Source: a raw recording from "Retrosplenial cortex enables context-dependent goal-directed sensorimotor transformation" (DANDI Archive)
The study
The authors ask how context changes the flow of cortical activity from sensation to movement. Thirsty head-fixed mice lick for water within 1 s of a 3 ms whisker deflection, rewarded under only one of two background noises, which alternate every 20 trials. Licking after a 10 ms tone is always rewarded.

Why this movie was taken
It is one recording of many, not chosen for what it shows. Awake mouse RD055 (female), left dorsal cortex through the cleared skull, widefield; single cells are not resolved. GCaMP6f in layer 2/3 excitatory neurons (line inferred): brighter means more population calcium, but blood volume also alters brightness, uncorrected here. No motion or bleaching correction. One dF/F panel, minus each pixel's 25th percentile in the clip; black -2.1%, white +3.7%. Anterior right, lateral up, midline along the bottom; top right corner outside the brain, can flicker. 200 frames, 0-29.85 s, 0.15 s apart, each averaging 15 raw frames; 0.8 px smoothing. Pixels 27.8 µm, enlarged 2x. Pink noise (whisker rewarded). Whisker deflection 2.9 s, first lick about 3.6 s, water; no-stimulus trials 12.2 and 20.2 s, no lick response. Other movements not listed. Approximate positions (x from left, y from top, %): whisker S1 (36,42), whisker S2 (34,26), auditory (26,18), tongue/jaw S1 (61,41), tongue/jaw M1 (74,52), anterolateral motor (80,66), whisker M1/M2 (70,81), retrosplenial (43,90).

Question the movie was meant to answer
Does cortical brightness change around the whisker stimulus, licking and no-stimulus trials, where and when?

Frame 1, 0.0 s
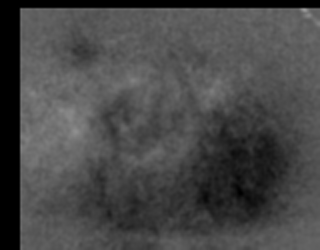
Layer 2/3 excitatory neurons across this mouse's left dorsal cortex are in a quiet pre-stimulus state, most clearly in the frontal motor areas. Tongue/jaw M1, anterolateral motor cortex and whisker M1/M2 together sit well below their own low-activity reference, roughly 1-2% down, while whisker S1 and S2 lie nearer theirs and cortex behind whisker S1 is slightly above. A small patch near auditory cortex is also low.

These neurons link sensation to action. In other work, a whisker deflection reaches S1 through brainstem and thalamus, engages S2 within tens of milliseconds, and then recruits whisker motor and, when the mouse licks, tongue/jaw and anterolateral motor cortex. Spikes admit calcium, which GCaMP6f reports as a population sum, including neuropil.

Pink noise now signals that the whisker deflection at 2.9 s is worth a lick, so the recording can ask whether activity passes from whisker areas to motor areas, and whether no-stimulus trials without licking differ.

The frontal low probably reflects less firing while the mouse sits still, awaiting a stimulus. Greater blood volume absorbing light after earlier activity could contribute, and one frame cannot separate the two. The coherent regional pattern nonetheless suggests that neighbouring motor areas share a state.

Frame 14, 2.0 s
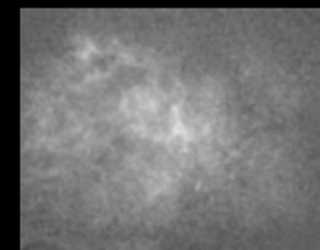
Cortex leaves its low state on its own, about 0.9 s before the whisker deflection, so this rise cannot be a whisker response. The quiet I described at 0.0 s was therefore a passing state, not a steady pre-stimulus baseline.

The low first spreads: by 0.3 s it includes much of whisker S1 and medial cortex, while a patch behind whisker S1 brightens, then falls low by 0.6 s. Recovery is uneven, with a band from auditory cortex through S2 toward anterior S1 by 0.9 s, tongue/jaw S1 by 1.4 s, then a broad, faster rise by 2.0 s, strongest between whisker and tongue/jaw S1. Frontal motor areas join it, climbing about 2% from their low to roughly 0.6-1.0% above reference, less than the 1.5% in whisker S1.

Layer 2/3 populations probably fire together in a spontaneous wave, perhaps with whisking, body movement or arousal. The last jump seems fast for blood volume alone, but its thin, branching detail could include vessel or brain motion.

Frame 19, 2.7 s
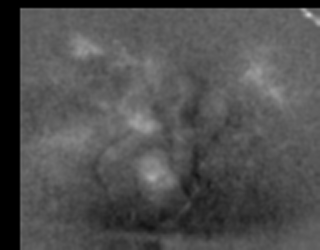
Cortex narrows its spontaneous rise into a brief, strong burst medial to and between whisker and tongue/jaw S1, still before the 2.9 s deflection. That position fits limb and trunk somatosensory cortex with adjoining motor cortex, so sensory feedback and motor drive from a posture shift or limb movement probably recruit these layer 2/3 neurons; the movement itself is not recorded here.

At 2.1 s a medial patch brightens along with posterior, probably visual, cortex and the far anterolateral edge. By 2.2 s activity peaks in the more anterior limb territory while the posterior patch is already fading. The burst holds through 2.4 s, falls by nearly half by 2.5 s and to about 0.5% by 2.7 s, a decay fast enough for GCaMP6f after firing stops. Two somatosensory foci of about 1.2% then remain, in medial limb cortex and whisker S1, auditory cortex stays about 1% up, and medial and whisker motor cortex have gone low.

That low could be reduced firing or added blood volume, but its sharp edge near the midline and thin dark lines suggest some brain or vessel motion. The whisker input will therefore arrive on a falling, uneven background.

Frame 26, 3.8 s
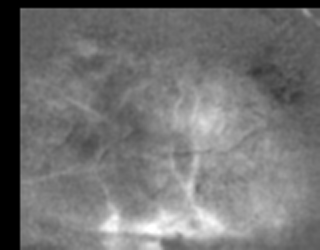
Whisker input, if it registers at all, is soon overtaken by a much larger sensorimotor activation that starts before the first detected lick. By 3.0 s whisker S1, and more weakly S2, stand out by only about 0.5-0.9% as surrounding cortex falls. This fits a whisker response, but rises this large recur in this clip without a stimulus, and in another recording of this mouse a deflection raised whisker S1 by nearly 4% within 0.4 s. The evoked response here is therefore weak or absent.

From 3.1 s tongue/jaw S1, tongue/jaw M1, anterolateral motor cortex and whisker M1/M2 rise together, with no order between them. Activity peaks at nearly 3% just medial to tongue/jaw S1 at 3.5 s and eases there by 3.8 s. Layer 2/3 neurons there probably combine lick preparation with feedback from jaw or whisker movements that precede tongue contact.

A calcium-insensitive GFP mouse in the same task also brightens before its first detected lick, by about 1.5% over whisker M1/M2 and more than 3% near the midline, but hardly over tongue/jaw cortex. The orofacial rise is thus the safest as calcium. The strip beside the midline, including retrosplenial cortex, keeps brightening through 3.8 s with bright vessels converging on it, while the far anterolateral edge darkens; the GFP mouse shows both, so blood leaving large veins, reported at locomotion onset [PMC11931294], or brain motion probably dominates.

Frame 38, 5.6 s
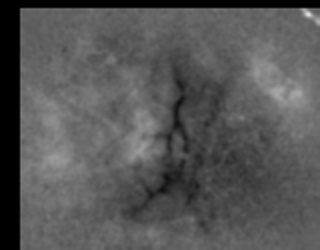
Neural activity shifts to limb cortex, then blood flow to the active region probably rises. By 4.3 s a new focus appears in probable limb S1, and at 4.5 s activity peaks there and across into tongue/jaw S1, with a separate patch near S2 by 4.7 s. Layer 2/3 neurons are probably driven by sensory feedback and motor commands as the mouse licks and shifts posture. By 5.0 s the signal is weaker and lies mainly over whisker and limb cortex; frontal motor areas fall toward reference and are slightly low by 5.6 s.

From 5.3 s a branching vessel tree darkens through the earlier active zone, sharply by 5.6 s. About 0.8-1 s after the 4.5 s peak, this fits arterial dilation: more haemoglobin absorbs light, so the frontal low may be partly vascular. A calcium-insensitive GFP mouse shows similar dark trees within about 1 s of its lick.

The midline strip peaks at 4.1 s, holds until 4.5 s and largely disappears by 5.0 s, with bright vessels converging on it, probably veins holding less blood or displaced by movement. The far anterolateral edge reverses from dark to bright, so it is also suspect.

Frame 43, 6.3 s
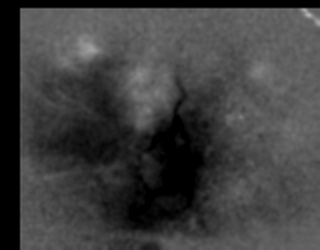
Blood volume probably now dominates the signal in medial sensorimotor cortex. The branching vessels darken first. From 5.8 s the darkness fills the tissue between them, and by 6.3 s probable limb cortex forms a core at or below the display floor, so its depth is unknown. This order fits arterial dilation followed by blood filling smaller vessels, about 1.5-2 s after the 4.5 s activity. Firing beneath it could be falling, or continuing unseen.

A second, more diffuse low starts behind whisker S1, probably in visual cortex, by 5.8 s and spreads over posterior whisker S1 and S2. Without a clear vessel tree there, reduced firing is as plausible as added blood.

Whisker S1 stays active along its medial edge at 5.7-6.0 s, then activity contracts to a small patch at its anterolateral edge by 6.3 s while most of it goes low. This may reflect whisking ending, although advancing absorption could trim it. A patch near auditory cortex emerges by 6.2-6.3 s. The far anterolateral patch fades, and frontal motor cortex stays slightly below its reference.

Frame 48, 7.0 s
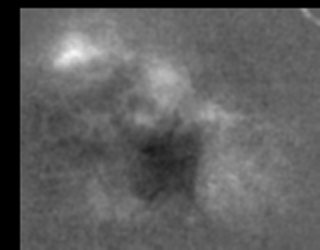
Layer 2/3 populations launch a new activation across orofacial and motor cortex while the limb-area low shrinks. Motor cortex strengthens from 6.5 s. In whisker S1 the anterolateral patch dims at 6.6-6.8 s while cortex behind it recovers, then both brighten in separate foci by 6.9 s, strongest at the anterior edge toward the face area by 7.0 s, when tongue/jaw S1 joins. Together these suggest a whisking or licking bout, with motor drive and sensory feedback mixed; no movement is recorded here. The patch near auditory cortex grows steadily to become the brightest site, perhaps from self-made sound, since the noise is continuous.

The dark core contracts onto probable limb cortex and its vessels fade, consistent with arteries narrowing again. It lightens abruptly between 6.9 and 7.0 s, by about 0.8%, whereas comparable lows in a calcium-insensitive GFP mouse cleared by at most about 0.5% per 0.15 s, so returning calcium probably contributes. Blood alone still gave that mouse a similarly deep low, so how much reduced firing deepened this one is unresolved. The posterior low fluctuates fast before fading, favouring a neural component there.

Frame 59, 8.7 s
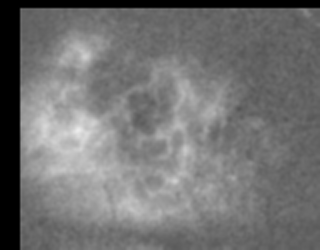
Layer 2/3 activity peaks in orofacial and motor cortex, then shifts to posterior cortex, broken by a second orofacial burst. Tongue/jaw S1, tongue/jaw M1 and anterolateral motor cortex peak together at 7.2 s. By 7.4 s the limb-area low has largely lifted and the former posterior low has reversed. Frontal activity then fades while probable visual cortex brightens through 8.1 s, weakens at 8.4 s and surges by 8.7 s, now with a band just lateral to retrosplenial cortex. Such quick swings favour firing over blood volume, perhaps as movement gives way to a quieter or visually engaged state. Auditory cortex joins this broader rise, weakening my self-made-sound guess.

Tongue/jaw cortex dips at 8.1-8.4 s, about 1 s after its activation; its streaky darkness suggests added blood alongside less firing. Tongue/jaw S1 jumps by nearly 2% at 8.5 s, together with posterior cortex and in a single step, so renewed firing rather than vascular clearing probably ends the dip.

By 8.7 s whisker and limb cortex break into darker islands separated by brighter strips. Perhaps S1 subfields are quiet while their borders stay active, but the strips could partly be veins holding less blood.

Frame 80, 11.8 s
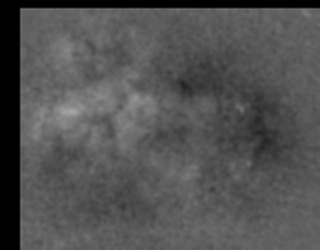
Layer 2/3 populations pass through a limb burst and a near-global spontaneous activation, then fall quiet just before the no-stimulus trial at 12.2 s. Probable limb cortex fires strongly at 8.9-9.0 s, reaching about 3.5%, and fades by 9.4 s, while neighbouring whisker S1 sinks, lowest at 9.6 s. Activity behind narrows to a lateral, probably visual, focus that lasts through 10.5 s. Orofacial and frontal motor cortex recover by 10.2 s, whisker S1 peaks at 10.5 s, and by 10.8 s most of dorsal cortex is active. The peak then moves into tongue/jaw S1 at 11.0-11.1 s. Such breadth suggests arousal or a body movement rather than one sensory input.

The S1 islands fill at different times and one near its anterior edge persists at 10.8 s, so they probably are partly independent subfields; the curved strip holding its place between them still fits a vein or a subfield border.

Frontal cortex drops first, by 11.4 s, and by 11.8 s anterolateral cortex and cortex lateral to tongue/jaw S1 are lowest, with whisker S1 and posterior cortex modestly active. Firing probably falls, though blood added after the 11.1 s peak may deepen the low.

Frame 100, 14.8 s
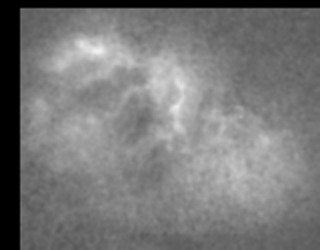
No stimulus arrives at 12.2 s, yet layer 2/3 populations fire in spontaneous foci by 12.3 s, one squarely in whisker S1 and a weaker one in tongue/jaw S1. Ongoing activity can therefore match the modest rise seen at 3.0 s.

Blood volume probably rises next. Branching vessels darken through S1 and S2 from 12.0-12.3 s, and a dark core fills around them by 12.9 s, about 2 s after the strong 10.8 s activity there. The low then becomes diffuse and reaches medial and motor cortex by 13.3 s, where reduced firing probably contributes. A compact focus in medial limb cortex jumps by more than 2% at 13.5 s and is largely gone by 13.8 s, probably a brief limb or trunk movement. The far anterolateral edge brightens from 12.9 s and fades by 14.4 s, but remains suspect.

A new activation follows without a listed stimulus: auditory cortex leads from 13.5 s, then motor cortex and, by 14.8 s, cortex lateral to tongue/jaw S1 join, perhaps through arousal or movement. Part of whisker S1 lags. Its curved strip now brightens roughly where the vessel darkened, favouring a vessel over the subfield border I suggested.

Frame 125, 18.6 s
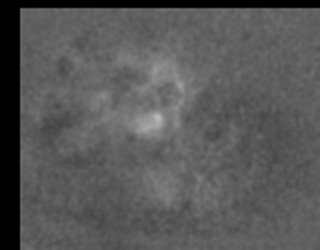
The activation that began without a listed stimulus becomes near-global by 15.5 s. Layer 2/3 activity peaks along the medial, limb-side edge of whisker S1, which lagged at 14.8 s, while two islands in whisker S1 and toward S2 stay low. The split suggests that S1 subfields are recruited separately, perhaps by body movement or whisking. By 16.1 s this edge has mostly faded while motor cortex stays active; a lateral, probably visual, focus peaks at 15.8 s, dips at 16.4 s and persists through 16.8 s. A second, brief burst fills lateral whisker S1 at 16.4-16.5 s, including ground the islands had occupied, so those neurons can fire strongly too.

S1 and S2 then sink low by 16.8 s, with the darkest core at 17.0-17.4 s in whisker S1. Coming about 0.5-1 s after that burst and nearly 2 s after the medial one, this fits added blood; falling firing probably starts it. A branching vessel also darkens in motor cortex from 15.9 s.

Limb and adjoining motor cortex reactivate by 18.0 s, then largely fade by 18.6 s as frontal cortex falls to reference. A compact focus at medial whisker S1 remains just anterior to the former dark core, so firing probably continues there.

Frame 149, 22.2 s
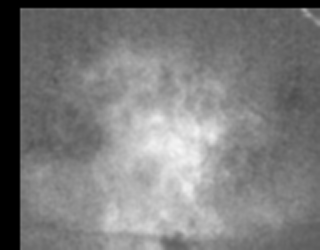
Orofacial circuits become active around the no-stimulus trial without a lick response, so their activity is not specific to a detected lick. By 19.8 s, about 0.4 s before trial onset, layer 2/3 populations fire strongly across tongue/jaw M1 and anterolateral motor cortex, with S2 and the medial edge of whisker S1. Frontal activity has mostly faded by 20.3 s, then two foci stand out at 20.9-21.0 s, one of about 3% in tongue/jaw S1 and one between tongue/jaw M1 and anterolateral motor cortex. Jaw movement or an aborted lick could link them; this weakens lick preparation as a specific reading of 3.3-3.5 s.

Auditory cortex falls low at 21.0 s, and branching dark vessels appear there by 21.6 s, fitting delayed blood volume with possible reduced firing.

Whisker S1 and S2 then fire at 21.9-22.1 s, and by 22.2 s a much larger activation spans limb cortex, medial whisker S1 and retrosplenial cortex, probably during a body movement. The sharp midline edge and dark patch suggest brain or vessel motion, so its medial extent is unreliable.

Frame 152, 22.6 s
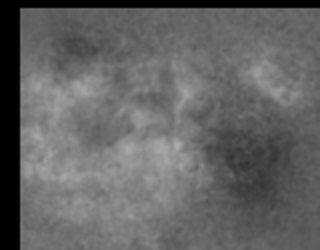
Layer 2/3 populations end the sensorimotor burst within about 0.4 s, as activity shifts backward. At 22.4 s the burst tightens to its brightest point in probable limb cortex just medial to whisker S1, while retrosplenial cortex is already fading. It dims at 22.5 s and by 22.6 s leaves only a weak, diffuse remnant. This is fast enough for GCaMP6f after synchronous firing stops, and fits a brief posture or limb movement ending.

Cortex behind whisker S1, probably visual, brightens by 22.6 s, as it did after the motor activity before 8.7 s. Motor cortex between tongue/jaw M1 and whisker M1/M2 instead sinks steadily. Without a clear vessel tree there, reduced firing probably leads, with blood added after the earlier frontal activity possible.

The sharp midline edge and dark patch largely vanish as the far anterolateral edge abruptly brightens, supporting my motion reading. Some of the rapid medial fall is therefore probably brain or vessel displacement reversing.

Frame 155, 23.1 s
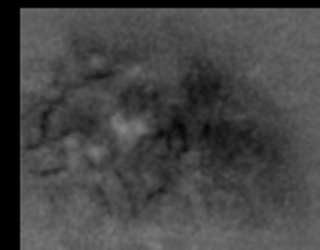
Blood flow to dorsal cortex probably rises now as the broad layer 2/3 activity ends. Thin vessels first darken at 22.9 s, then sharpen by 23.1 s into a long arc behind and lateral to whisker S1 and a small loop in probable limb S1. This fits dilating arteries, whose added haemoglobin absorbs light. It begins about 0.5-0.7 s after the burst peak, close to the lag of the 5.3 s vessels, so filling of the tissue between them would be expected to come later; these vessels could also answer activity before the burst.

The motor low spreads laterally through tongue/jaw S1 from 22.8 s, with dark cores medial to it and along its lateral side. Diffuse onset before clear vessels suggests reduced firing, now deepened by blood.

Whisker S1 keeps a compact, two-lobed focus along its posteromedial side, about 1 mm behind the one at 18.6 s. Those neurons probably are still firing, perhaps with whisking, although the darkening surroundings exaggerate it. The posterior, probably visual, activation breaks into small remnants, so the backward shift was brief.

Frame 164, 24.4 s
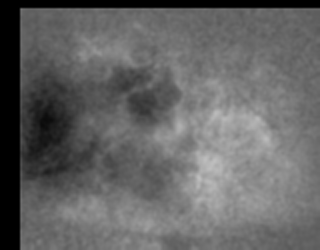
Layer 2/3 activity across somatosensory and posterior cortex collapses, while orofacial and motor cortex recovers first. At 23.2 s a fine dark vessel network shows across somatosensory and posterior cortex, and by 23.4 s the tissue between has filled in: whisker S1, limb cortex and probable visual cortex reach the display floor and S2 comes close, ending the whisker S1 focus. The midline strip is spared and motor cortex, already low, does not reach the floor, arguing against a general light loss. The vessel-first order supports added blood after the 22.4 s burst. Parts of whisker S1 drop by more than 2.4% in 0.3 s, beyond the 1.6% steepest fall in a calcium-insensitive GFP mouse, so synchronous silencing, like a local down state, probably adds to it; brain motion could contribute.

Activity returns beside tongue/jaw S1 by 23.6 s and near tongue/jaw M1 by 23.7 s, dips at 23.9-24.0 s, then forms a strong orofacial band by 24.2-24.3 s that spreads medially toward whisker motor cortex by 24.4 s, perhaps with jaw and whisker movement. Limb cortex lightens quickly, suggesting renewed firing. Whisker S1 and S2 keep dark islands, again consistent with subfields, and visual cortex stays lowest.

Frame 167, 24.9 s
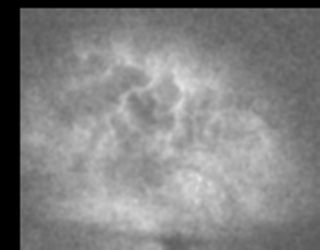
Layer 2/3 populations complete the recovery from front to back, ending in near-global activation within half a second. Motor cortex medial to tongue/jaw S1 peaks first, at 24.6 s, while an active front pushes the visual-cortex low toward the posterior edge. By 24.8 s only a remnant is left, and by 24.9 s it is gone. Blood rarely clears that fast, so synchronous refiring after a down state probably drives the rebound, perhaps with arousal or movement; no stimulus is listed.

Local peaks differ in timing: auditory cortex and a compact whisker S1 focus are strongest at 24.8 s and fade by 24.9 s, as cortex anterior to S2 and lateral to tongue/jaw S1 strengthens. Retrosplenial cortex also brightens.

The islands in anterior whisker S1 and near S2 lag again, though much less dark. The strips around them sharpen into a thin branching network, which favours vessels holding less blood over active subfield borders.

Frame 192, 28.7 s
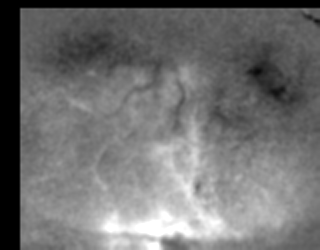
Layer 2/3 activity moves backward, then ends in a sensorimotor burst without a listed stimulus. Limb cortex just medial to whisker S1 peaks at 25.2 s as the global activation fades. By 25.5 s a focus stands just behind whisker S1, probably in parietal or higher visual cortex; it extends into medial whisker S1 at 25.8 s and forms a band reaching S2 at 26.1 s, while auditory cortex stays near reference. A smaller focus behind whisker S1 persists through 27.4 s, as whisker S1 and S2 strengthen again.

From 27.8 s probable limb cortex just medial to tongue/jaw S1 fires strongly, peaking at 28.1 s and fading by 28.7 s. Meanwhile the midline strip becomes very bright, with vessels converging on it, while auditory cortex and the far anterolateral edge darken. This closely resembles 3.5-4.1 s, and the midline and edge changes recur around licks in another recording of this mouse, so a lick or a similar movement probably drives both; the pattern is not specific to whisker input. A calcium-insensitive GFP mouse shows the same midline and edge changes, so these are not calcium.

The bright S1 strips turn into sharp dark vessels by 28.7 s. Arteries narrowing and then dilating fit better than the veins I proposed, though motion could contribute.

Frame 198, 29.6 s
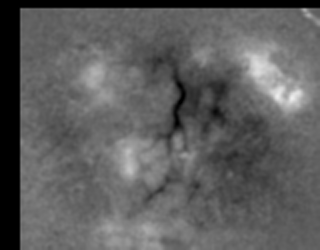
Blood flow to sensorimotor cortex probably rises again after the 28.1 s burst. The vessel between whisker and tongue/jaw S1 darkens steadily in place, and by 29.4-29.6 s dark branches run toward limb cortex. This gradual deepening favours arterial dilation over brain motion, as I proposed at 28.7 s, although the thinner S1 branch behind it fades, so dilation is not uniform.

A diffuse low fills tongue/jaw S1 and M1 from 28.9 s, as at 5.0-5.6 s. Reduced firing and added blood probably combine there.

Layer 2/3 activity contracts within this darkening field. A broad patch over limb cortex shifts backward after 29.3 s to a compact focus medial to whisker S1 by 29.6 s, perhaps in trunk, hindlimb or parietal cortex, while another focus persists between S2 and auditory cortex, probably reflecting continued local firing.

The midline strip halves by 28.9 s and keeps fading, and the far anterolateral edge turns from dark to bright, again as after the lick. This repeat supports a shared movement with vascular aftermath, but neither signal can be read as calcium alone.

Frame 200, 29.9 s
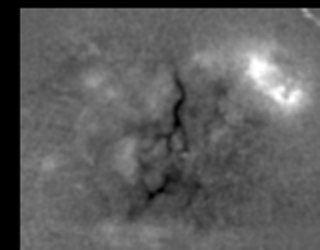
Blood volume probably keeps rising in limb cortex, now entering tissue as well as vessels. The medial branch darkens and lengthens backward toward the midline, and by 29.9 s a diffuse low forms around its anterior end, about 1.8 s after the 28.1 s burst. This repeats the vessel-then-tissue order of 5.6-6.3 s. The lateral trunk instead thins slightly, so dilation is now strongest nearer the former burst.

The layer 2/3 foci medial to whisker S1 and between S2 and auditory cortex fade, probably from less firing, with absorption trimming the first; the continued firing I proposed at 29.6 s is therefore already waning. Tongue/jaw cortex lightens within 0.3 s, suggesting some returning calcium. The far anterolateral edge brightens further but remains suspect.

Overall, cortical brightness changes around the whisker deflection and licking, but similar sensorimotor activations and delayed vascular lows occur without a listed stimulus, so this single trial cannot isolate a whisker-to-lick sequence.

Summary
Layer 2/3 excitatory neurons fire in shifting regional patterns, and their calcium signal mixes with the blood volume that firing probably recruits. Motor cortex began low (0.0 s), and a spontaneous burst in probable limb cortex ended before the whisker deflection. Whisker S1 and S2 then rose only weakly at 3.0 s. Orofacial and motor cortex, including anterolateral motor cortex, rose together from 3.1 s, peaking near 3% just medial to tongue/jaw S1 at 3.5 s, before the first lick at about 3.6 s. Limb cortex peaked at 4.5 s. Dark vessels followed by 5.3-5.6 s, and a dark core filled limb cortex by 6.3 s, probably added blood with an uncertain share of reduced firing. Without listed stimuli, a limb burst came at 9.0 s, near-global activations at 10.8 and 15.5 s, and a whisker S1 burst at 16.5 s. Orofacial and frontal motor cortex rose at 19.8 s, and limb cortex burst at 22.4 s. Somatosensory and posterior cortex went dark after 23.1 s, vessels first, then recovered from front to back by 24.9 s. Another burst at 28.1 s was followed by dark vessels through 29.9 s. Arousal and body movement probably drove much of this, but neither was recorded here.

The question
Partly. After the deflection, whisker S1 and, more weakly, S2 rose by only about 0.5-0.9% at 3.0 s, no more than many spontaneous steps here and far less than the nearly 4% in another recording of this mouse. Tongue/jaw S1, tongue/jaw M1, anterolateral and whisker motor cortex rose together from 3.1 s, before the first detected lick. A calcium-insensitive GFP mouse brightened similarly over whisker motor cortex and the midline before its lick, but hardly over tongue/jaw cortex, so the orofacial rise is the best-supported calcium signal. Limb cortex and part of tongue/jaw S1 were active at 4.3-4.7 s. Brightness also changed around the no-stimulus trials: foci in whisker and tongue/jaw S1 at 12.3 s, orofacial and frontal activity at 19.8 s (before onset), tongue/jaw foci at 20.9-21.0 s. The stimulus is therefore not the only source of these patterns. One whisker trial, no movement record, uncorrected blood volume and 0.15 s sampling leave causes and the fast S1-to-S2 order unresolved, and one noise context cannot test context.

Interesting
1. One vessel between whisker and tongue/jaw S1 is dark at 6.3 and 29.9 s but bright at 14.8 s, along the same course. This fits an artery dilating after activity and narrowing at other times. Confidence is moderate, since motion could contribute. Haemoglobin reflectance imaging and two-photon diameter measurements would test it.

2. Islands in whisker S1 and near S2 stay low while their surroundings activate (14.8, 15.5, 24.4 s), yet lateral whisker S1 fires strongly at 16.5 s. They may be separately recruited subfields, or patches with their own blood supply. Confidence is low to moderate. Mapping single whiskers and vessels in this mouse, with haemodynamic correction, would separate these.

3. Somatosensory and posterior cortex go dark within 0.3 s of 23.1 s, a vessel network darkening before the tissue; orofacial and motor cortex recover first, visual cortex last (24.4-24.9 s). This could be a blood-volume rise combined with a local down state that ends in a front-to-back wave, perhaps with movement. Parts of it change faster than anything in the GFP mouse, which favours some neural silencing. Confidence is moderate for the order, low for the mechanism. Multi-site electrodes with face and body video, plus a calcium-insensitive control wavelength, would test it.

